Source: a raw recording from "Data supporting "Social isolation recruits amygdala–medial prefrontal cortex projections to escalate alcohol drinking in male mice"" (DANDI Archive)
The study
The authors image neurons of the basolateral amygdala or medial prefrontal cortex in male mice before or during social isolation, in a cued two-bottle drinking task and a resident-intruder task. In prefrontal recordings, amygdala axon terminals are stimulated optogenetically on some trials or days.

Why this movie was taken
It is one of many recordings collected to compare neural activity across drinks, social conditions and stimulation; it was not chosen for what it shows. Mouse Cohort13b-M2-1, freely moving, before isolation; 10% sucrose and water both offered, no optogenetic stimulation (trial 3 of 30). Prelimbic cortex, one-photon miniscope through a GRIN lens; GCaMP7f brightens when a neuron is active. Left: background-filtered fluorescence, fixed contrast. Right: rise above each pixel's 25th percentile in this clip (a difference, not dF/F). The clip runs 0 to 59.7 s in 200 frames, about 0.3 s apart, each averaging 3 raw frames. Cue light at 9.8 s, signalling about a minute of access; 50 sucrose licks from 45.9 to 52.9 s; no water licks recorded. No motion or bleaching correction by the preparers; the stored movie looks spatially band-pass filtered. Scale not recorded; the view may be rotated or mirrored; the animal is not visible.

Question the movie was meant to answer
Does prelimbic activity change around the cue or sucrose licking, and if so, when and in which parts of the field?

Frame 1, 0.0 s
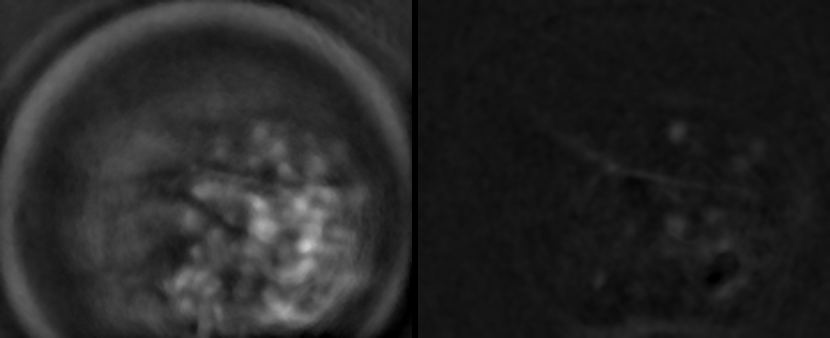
Prelimbic neurons carrying GCaMP7f are being watched through a GRIN lens in a mouse that is free to move. When a neuron fires, calcium enters through voltage-gated channels and binds the sensor, which brightens within a fraction of a second and fades more slowly, so each flash reports a burst of spikes rather than single ones. In other work, prelimbic pyramidal cells, held in check by local interneurons and driven by thalamus, amygdala and hippocampus, signal cues, actions and reward in sparse, mixed subsets. Here the test is whether such subsets change at the cue (9.8 s) or during sucrose licking (45.9 to 52.9 s).

The labelled cells crowd one sector of the lens, as rounded, overlapping somata; the rest is dim, probably through weaker expression or poorer focus. Dark branching lines among them are blood vessels, where haemoglobin absorbs light.

Before the cue, the network is quiet: only a few soma-sized spots, one above the main vessel and a few below it, sit modestly over their own low baseline. The thin streak along that vessel is more likely a small tissue shift or change in vessel calibre than firing. One patch in the labelled cluster lies below its baseline, which could be low activity or displacement; one frame cannot separate these.

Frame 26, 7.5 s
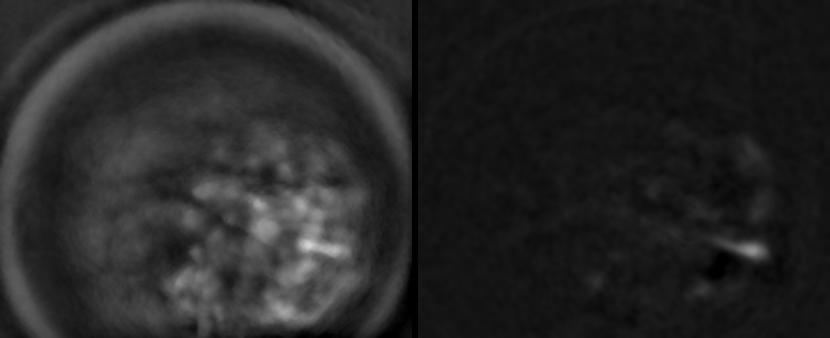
Single prelimbic neurons fire in turn while the population stays quiet. One cell in the labelled cluster brightens at about 1.2 s, dims, then brightens again near 3.6 s; another spot lights up along the main vessel at 2.4 s. The largest event is a neuron at the outer edge of the cluster, silent at 6.3 s and strongly bright at 7.5 s, which fits a burst of spikes. Its signal tapers from a soma-like end into a straight process, probably an apical dendrite lying in the focal plane and filling with calcium as spikes propagate back into it. That would make it a pyramidal cell. The cue is still 2.3 s away, so this is ongoing activity, perhaps tied to unseen behaviour.

The thin streak I put down to tissue shift or vessel calibre could equally be a dendrite, since it runs roughly parallel to this process and fades by 5.1 s. The patch below baseline persists, so it is not a momentary jolt; a slow focus change or cells more active later remain possible.

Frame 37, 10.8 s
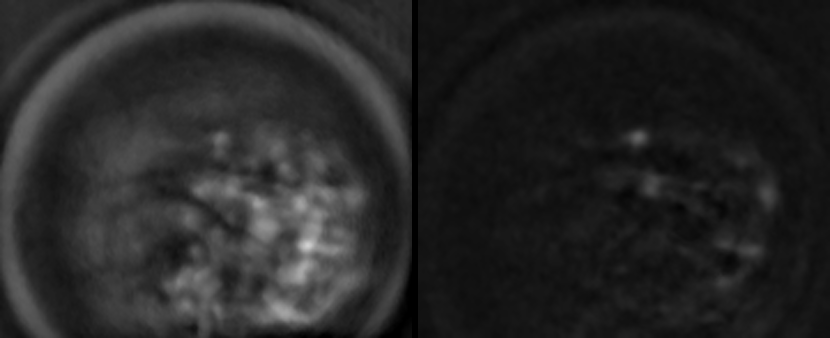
The prelimbic population passes the cue without a field-wide response; activity keeps moving among a few neurons. The bright presumed pyramidal cell fades over about 3 s, longer than GCaMP7f usually takes to clear after a brief burst, so it probably kept firing at a falling rate. Meanwhile a neuron beside the main vessel rises from 8.1 to 8.7 s and stays active, and one deeper in the cluster peaks near 9 s and declines. Both lead the 9.8 s cue, so the light did not start them.

The neuron above the vessel is the tempting cue responder, since it climbs from 9.9 to 10.8 s. But it is already faintly brightening at 9.6 s, so its rise began at or just before the light; the cue may have strengthened it but probably did not start it. Only a weak site at the cluster's outer edge, distinct at 10.8 s, comes on afterwards. Similar onsets preceded the cue, so chance or the start of a movement would fit both.

The patch below baseline nearly disappears at 10.2 s and partly returns, while faint streaks appear around it from 9.6 s. Small tissue displacement could do this, though two neurons bordering the patch are active then and their glow could contribute.

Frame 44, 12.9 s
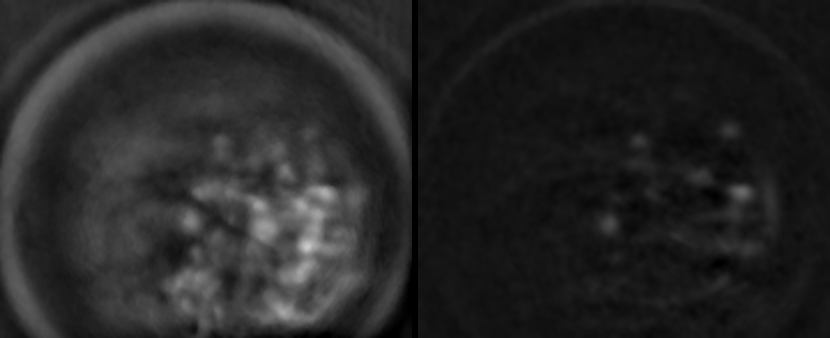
The set of active prelimbic neurons turns over, with the cells lit around the cue falling silent as others start. The neuron above the vessel is brightest near 10.8 s and roughly halves over the next 2 s, while the one beside the main vessel is almost gone by 12.3 s. Calcium is being cleared faster than new spikes admit it.

A neuron in the upper part of the cluster comes on at 12.0 s. At 12.6 s an isolated neuron across the vessel brightens abruptly, just as one in the outer cluster begins a rise that continues at 12.9 s; a weaker neighbour joins them. Their near-coincidence suggests shared input, though chance is possible. At 2.8 s after the cue they are late for a direct light response, so orienting or movement is a plausible but unseen driver.

The post-cue signal at the cluster's outer edge thins into a band along that edge while the lens rim also flickers, so tissue displacement may explain part of it.

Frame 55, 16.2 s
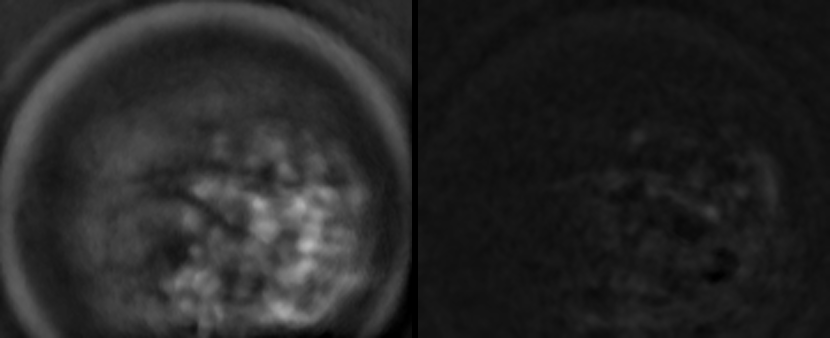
Prelimbic activity sinks back toward baseline, so the cluster of onsets near 12.6 s was a brief episode and not the start of a sustained post-cue state. The neuron across the vessel has mostly faded by 14.1 s and the outer-cluster cell dims steadily to 16.2 s, as expected when firing stops or slows and calcium is pumped out. The neuron above the vessel outlasts them, still visible at 15.0 s, probably through some continued firing.

Only one clear new event appears: a neuron in mid-cluster rises from 13.5 s, peaks near 15.0 s and fades. That gradual climb suggests repeated spikes, and its lone timing argues against a shared drive.

At 16.2 s a streak leads to this cell. It could be a dendrite, but it lies beside a dark strip just as the main vessel looks sharper, so tissue or focus shift is likelier. The deepening below-baseline patch and persistent outer-edge band may share that cause.

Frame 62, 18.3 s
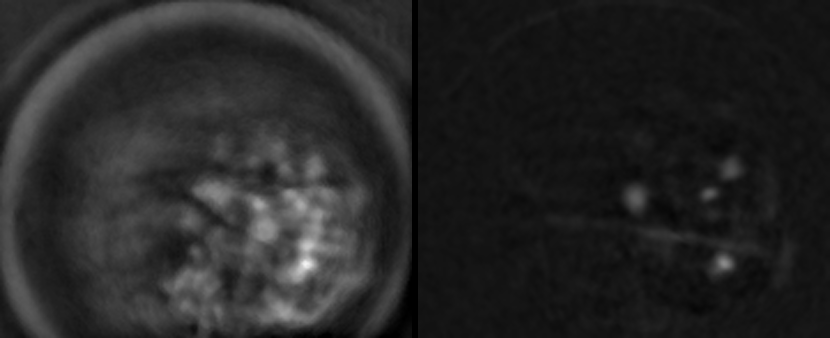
Four prelimbic neurons switch on within about a second, the strongest joint episode since the one near 12.6 s. A small mid-cluster cell leads at 17.4 s and then plateaus. A neuron beside the main vessel and one lower in the cluster climb from 17.7 s, and a fourth, toward the cluster's upper edge, rises last and is still brightening at 18.3 s. Continued climbing implies ongoing spikes, and the close timing suggests shared excitatory input. Coming about 8 s after the cue and 27 s before licking, the episode probably follows some unseen behaviour or internal state.

The lower neuron emerges within the patch that had sat below baseline. That weakens my displacement reading: its baseline is probably set by frequent later activity, so the earlier darkness was at least partly quiet.

A long, straight streak brightens alongside these cells without clearly joining any. It is probably a dendrite filling with calcium, although the faintly reappearing lens rim shows that some movement contributes.

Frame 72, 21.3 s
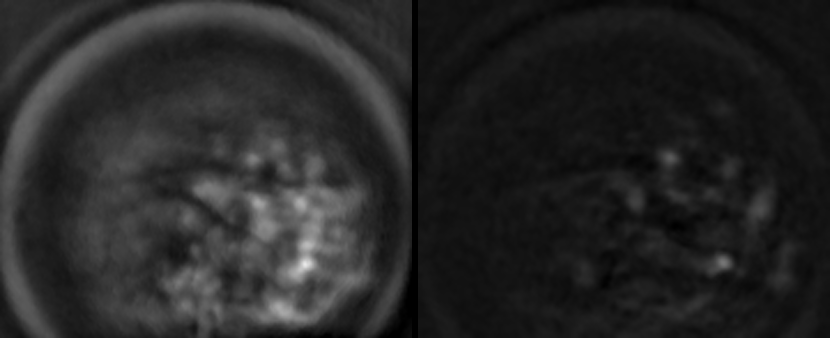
The joint episode winds down unevenly, and prelimbic activity passes to other cells. The upper neuron and the small mid-cluster one have lost about half their signal by 20.4 s, as firing slows or stops. The neuron beside the main vessel also dims at first but then levels off at roughly half its peak, and the lower neuron stays bright to 21.3 s. Both outlast ordinary sensor decay and are probably still firing, so a shared drive may have started the four cells but does not end them together.

Three others join in succession: a neuron near the cluster's upper limit, strongest around 19.2 to 19.8 s; one above the main vessel, faint at 19.8 s and bright by 20.4 s; and one at the outer edge, which is strongest near 20.4 s and then stretches without brightening further. This staggered turnover, 9 to 11 s after the cue, points to unseen behaviour or ongoing network activity.

The straight streak fades by 20.4 s with the faster-fading cells, supporting a dendrite. As it goes, the lens rim changes, mid-cluster darkens and faint lines follow the vessel, so tissue shift may contribute to its loss and to the stretching at the outer edge.

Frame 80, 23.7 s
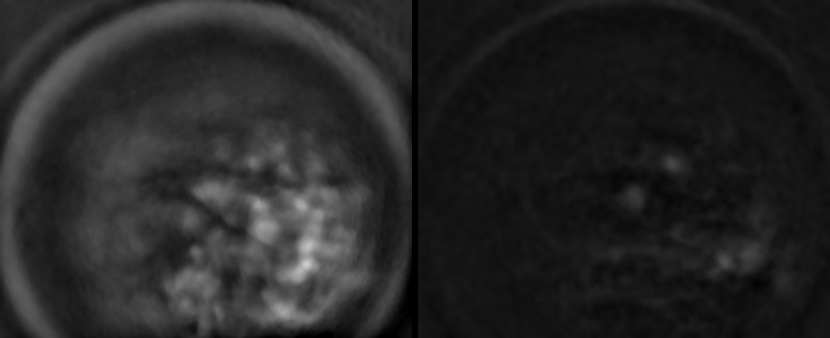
Prelimbic activity runs down further, with no clear new joint episode. The lower neuron holds its brightness to about 22.2 s, then fades through 23.7 s, so its prolonged firing has probably slowed or stopped. The neuron above the vessel dims more gradually, and the weak one near the cluster's upper limit is almost gone by 22.2 s. The cell beside the main vessel, recruited in the joint episode, barely changes throughout; a level that flat for over 2 s means new calcium is balancing clearance, so it is probably still firing.

The outer-edge signal I called a neuron lengthens into a band by 22.2 s, then survives as a diffuse patch beside the lower neuron, close to where the presumed pyramidal cell fired before the cue. One soma would not relocate, so a second active cell or a tissue or focus shift is likelier. The dark mid-cluster patch and the vessel-side streaks fade as the lens rim reappears, favouring displacement for those. Licking is still 22 s away, so this decline is unrelated to drinking.

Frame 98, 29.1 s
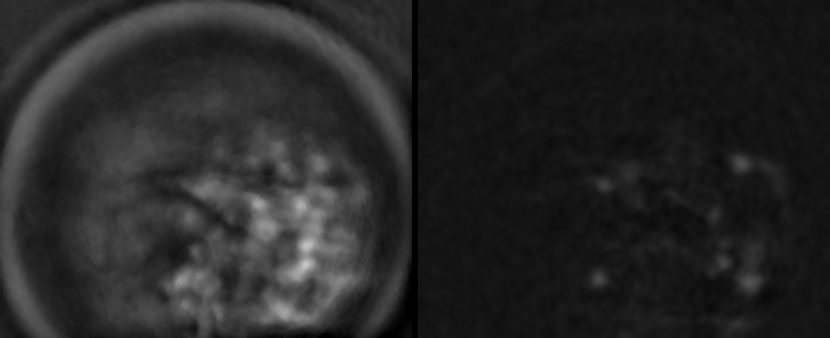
Prelimbic activity picks up again as single neurons come on in sequence, with no field-wide change. A small mid-cluster cell, at the place that fired near 15 s, appears at 24.6 s, is strongest near 27.3 s and then fades. A neuron in the separate lower group starts at 26.4 s, peaks by about 27 s and has lost only about half its signal by 29.1 s, so its burst probably tails off through continued firing. Another neuron near the main vessel is also bright at 27.3 s, so some shared drive is possible.

The outer-edge patch condenses into a compact body that stays put from 24.6 to 27.3 s, favouring a second active cell over displacement. The lower neuron beside it brightens again briefly near 25.2 s and then persists dimly, so it has fired again after its decline.

Streaks and the lens rim return at 28.2 s, indicating a tissue shift, but three soma-like spots remain distinct once the rim fades at 29.1 s: along the vessel, at the upper outer edge and below the outer-edge cell. These are probably newly active neurons, 17 s before licking.

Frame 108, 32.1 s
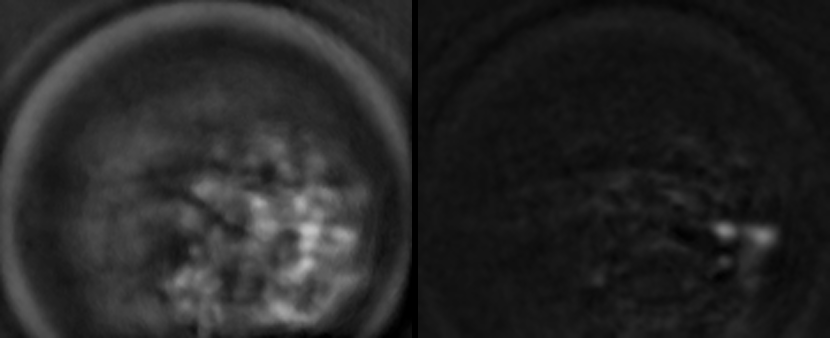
Two neighbouring prelimbic sites in the outer cluster switch on together as the rest of the population quietens. The cell along the vessel is nearly gone by 30.0 s and the one at the upper outer edge by 31.2 s, as expected when firing stops and calcium is cleared. The separate lower-group neuron fades more slowly and remains visible until about 31.2 s, probably through continued firing.

Both new sites are absent at 30.6 s, faint at 31.2 s and still climbing at 32.1 s, so calcium is entering faster than it is removed. They are probably two neurons sharing input; the faint bridge between them could instead make them parts of one cell, or be overlapping blur. Streaks and the lens rim return from 31.5 s, so displacement may exaggerate the rise, but two compact bodies brightening in place favour firing. At 22 s after the cue and 14 s before licking, their trigger is unknown.

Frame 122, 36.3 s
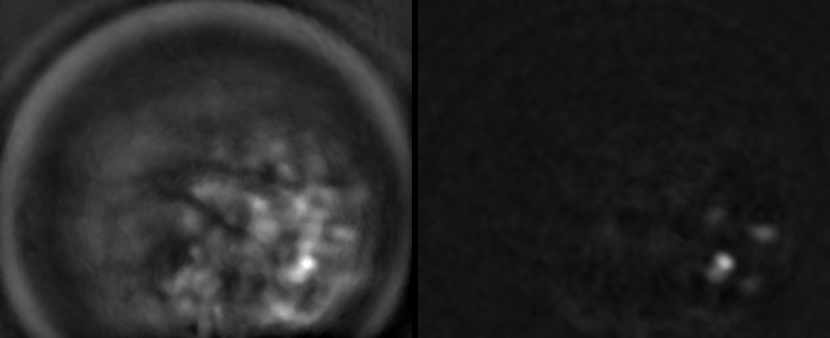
Prelimbic activity passes from one outer-cluster cell to another, still without a field-wide change. The two sites that came on together now part ways: the inner one is nearly gone by 34.2 s, while the outer one peaks near 33.6 s and fades slowly through 36.3 s. That makes two neurons likelier than one cell. The tapering bridge stays with the outer neuron, so it is probably that cell's dendrite, and the slow fade suggests firing continued at a falling rate.

The neuron across the main vessel that fired near 12.6 s fires again at 33.3 s, about as strongly, and fades within about 1.5 s; the one below the outer-edge cell also returns, near 33.6 s. Such repeats in the same places confirm that these spots are cells. The strongest new event is lower in the cluster: the lower neuron of the 18 s episode, barely visible at 34.8 s, is bright by 35.7 s and still climbing at 36.3 s, so spikes are probably still admitting calcium. The dimmer lobe beside it could be a neighbour or its proximal dendrite. The background is free of streaks by then, which argues against displacement. Licking is nearly 10 s away, so this could accompany approach, but the behaviour is unseen.

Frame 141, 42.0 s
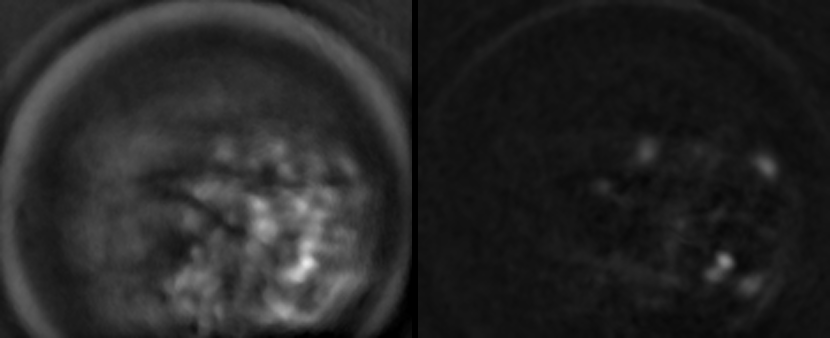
One prelimbic neuron keeps firing at a falling rate as activity shifts to other cells in the seconds before licking. The strong neuron low in the cluster peaks near 37.2 s and is still clearly lit at 42.0 s, a decline too slow for calcium clearance after one burst. Its dimmer lobe fades in parallel, favouring a proximal dendrite, though a co-driven neighbour remains possible.

The outer-cluster neuron is nearly gone by 40.2 s. A mid-cluster cell and one in the separate lower group rise briefly near 38.1 s, then subside; both sites were active around 27 s. The neuron just outside the strong one, active twice since 28 s, fires a third time, peaks near 40.5 s and then fades slowly. A site at the upper outer edge fires near 39.6 s, subsides, and rises again by 42.0 s, when one above the main vessel also comes on.

These last two, about 4 s before licking, could accompany approach to the spout, but the lens rim and streaks return and the upper cluster sharpens, so tissue or focus shift may inflate both.

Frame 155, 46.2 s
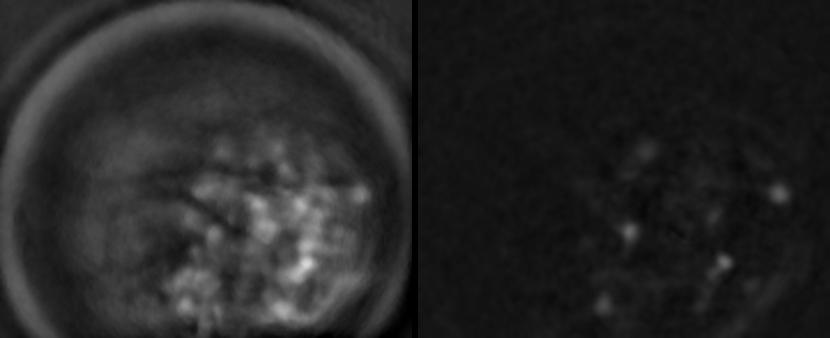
Several prelimbic neurons switch on within about 2 s as the mouse reaches the spout and starts to lick, the clearest joint episode since 18 s, though the population as a whole stays dim. A neuron at the cluster's outer edge starts by 44.7 s, peaks at 45.3 to 45.6 s and is already declining at the first recorded lick at 45.9 s, so sucrose taste cannot have started it; reaching the spout or preparing to lick is plausible. A mid-cluster cell rises weakly with it and subsides. The neuron below the main vessel also begins before contact, from about 45.3 s, and climbs on through 46.2 s, so approach or lick preparation may start it and licking or taste sustain it. Only the neuron in the separate lower group first appears at 46.2 s, within about 0.3 s of the first lick, and could carry contact, licking or taste input. Similar episodes occurred without drinking.

The neuron above the vessel fades slowly and stays visible after the lens rim dims, favouring real firing. The upper outer-edge signal stretches before fading, so displacement remains possible there. The strong low neuron keeps declining; a process extending from its dimmer lobe from 44.1 s supports a dendrite, though a neighbouring cell could look similar.

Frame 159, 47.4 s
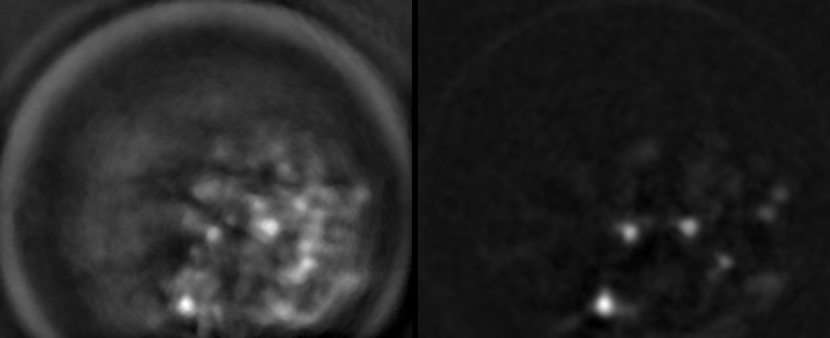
As licking gets under way, a few prelimbic neurons are driven progressively harder while others fall away, so activity shifts between cells without a field-wide rise. The separate lower-group neuron, faint at 46.2 s, climbs in every frame to become the brightest cell by 47.4 s, and a mid-cluster neuron comes on at 46.5 s and climbs beside it. A steady rise over about a second implies repeated spikes loading calcium faster than it is cleared. The neuron below the main vessel, which began before the first lick, keeps strengthening as well. All three gain most of their signal after the first lick, so contact, licking movement or sucrose taste could drive them, though one bout cannot separate these from chance.

The outer-edge neuron that preceded licking fades by 47.4 s, which fits a role in arrival or lick initiation better than in sustained drinking; a weak neighbour emerges beside it. The strong low neuron keeps declining. The lens rim faintly returns, but the rising somata stay in place, favouring firing over displacement.

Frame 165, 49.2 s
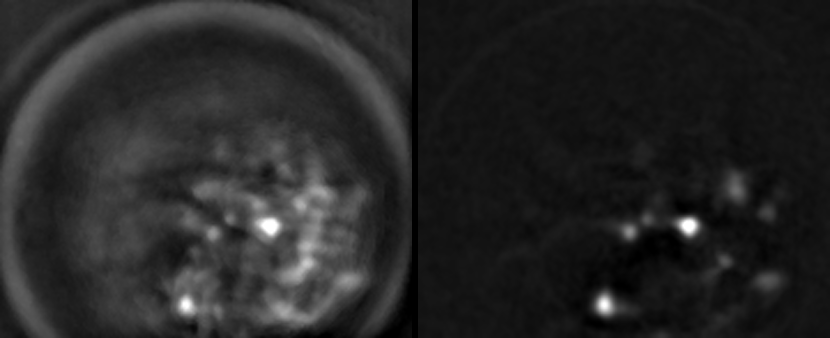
During sustained licking, two prelimbic neurons keep building their response while those recruited at the start level off or adapt. The mid-cluster neuron that came on at 46.5 s reaches the display ceiling by about 48.9 s and its bright area still widens at 49.2 s. A smaller cell beside the main vessel, barely detectable at 46.8 s, ramps steadily through the interval. Two to three seconds of continuous rise implies repeated firing through the bout, with calcium loading faster than it clears; taste, lick movement or reward value could each supply the drive. The separate lower-group neuron sits at the display ceiling from about 47.7 to 48.6 s, which hides its true peak, then starts to dim while licking continues. The neuron below the main vessel peaks at 47.7 s and declines slowly, fitting a response weighted to approach and lick onset.

Recruitment continues: the outer-edge patch strengthens until about 48.6 s and holds, and an upper-cluster site emerges from about 48.3 s and grows. Its diffuse outline suggests an out-of-focus cell or dendrite. Faint streaks near the vessel suggest slight tissue shift, and the darkening around the bright cells may partly come from spatial filtering, so it is weak evidence for inhibition.

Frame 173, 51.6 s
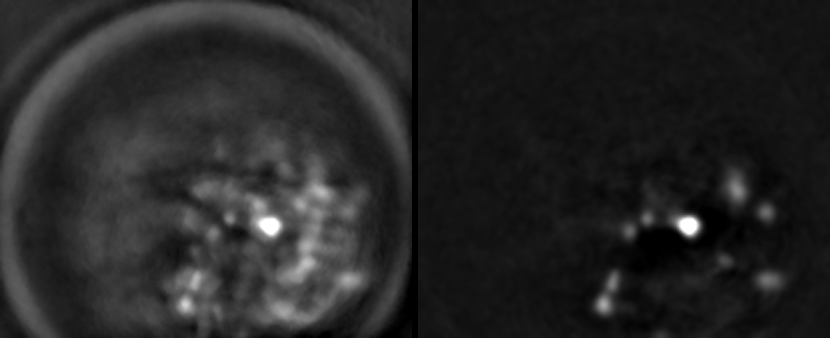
One mid-cluster prelimbic neuron dominates late in the bout as an early recruit drops out, so different cells carry different phases of drinking. Its signal stays at the display ceiling and its bright area still widens through 51.6 s. About 5 s of rising or sustained calcium implies firing throughout; lick movement, taste or reward value could drive it. The ramping cell beside the main vessel also keeps rising until about 50.4 s and then holds. The separate lower-group neuron instead loses about half its signal by 51.6 s although licking continues, which fits adaptation or weakening input, and the cell below the main vessel also fades.

Recruitment continues: the outer-edge patch strengthens until about 50.4 s and then dips slightly, a neuron above it climbs clearly from 50.7 s, and an elongated body beside the lower-group cell also appears at about 50.7 s and is bright by 51.3 s. That body is probably a second neuron or a dendrite; it brightens as its neighbour dims, arguing against simple blur. The upper-cluster site stays in place, favouring sustained activity. The dark halo deepens with the dominant cell, supporting spatial filtering over inhibition.

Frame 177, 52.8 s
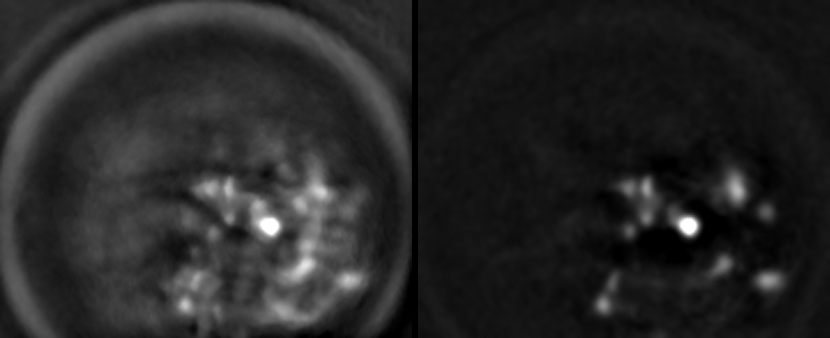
Prelimbic recruitment surges in the last second of the drinking bout: the area of raised signal grows about one and a half times between 51.6 and 52.8 s, before licking stops at 52.9 s. Above the main vessel, an elongated cell appears at 51.9 s, is bright by 52.2 s and then holds. A neighbour beside it is barely visible at 52.5 s and distinct by 52.8 s. Lower in the cluster, a tapering body climbs from about 52.2 s, stretching from the site of the earlier low neuron toward its dimmer lobe; it is a soma with a dendrite or two overlapping cells. The upper-cluster site and the outer-edge patch, both already active, strengthen by about a third. These cells could reflect late consumption, satiation or preparation to leave the spout; because they rise before the final lick, the end of licking did not trigger them. The lens rim faintly returns, so displacement may add a little to the common rise, but the new bodies are too large and compact to come from it alone.

The dominant mid-cluster neuron stays at the display ceiling and its saturated area stops widening, implying that its climb has ended. The neuron above the outer-edge patch dims slightly. The elongated body beside the lower-group cell now fades along with it, weakening my case for two independent cells.

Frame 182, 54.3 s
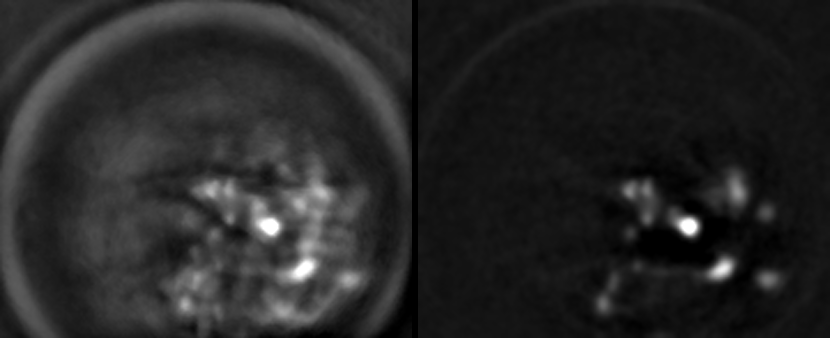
The prelimbic ensemble reaches its peak as licking ends at 52.9 s and then turns down, gradually but almost in unison, while one cell becomes more active. The late pair above the vessel, the outer-edge patch and the upper-cluster site are all strongest between about 52.5 and 53.1 s and lose roughly a quarter to two-fifths of their signal by 54.3 s. That common turn fits a drive tied to drinking that wanes when licking stops, with calcium clearing over the following seconds; a slight tissue shift near 53.1 s may sharpen the peak. The lower-group neuron simply continues its earlier decline.

The dominant mid-cluster neuron still reaches the display ceiling over a second after licking, but its saturated area is about a quarter smaller than at 52.8 s, so its firing has probably begun to slow too. Slow calcium clearance, lingering taste or reward value could keep it bright.

The tapering body low in the cluster is the exception, brightening through 54.3 s, so spikes are still admitting calcium faster than it is cleared. Its rise began before the last lick, so it may carry late consumption, bout termination or leaving the spout. Its brightest point now lies about half a soma away from the low neuron that fired at 18 and 36 s, while other cells stay in place, so a neighbouring, overlapping neuron is probably contributing. A faint line from its narrow end could be a dendrite, although it follows the edge of the filter's dark halo.

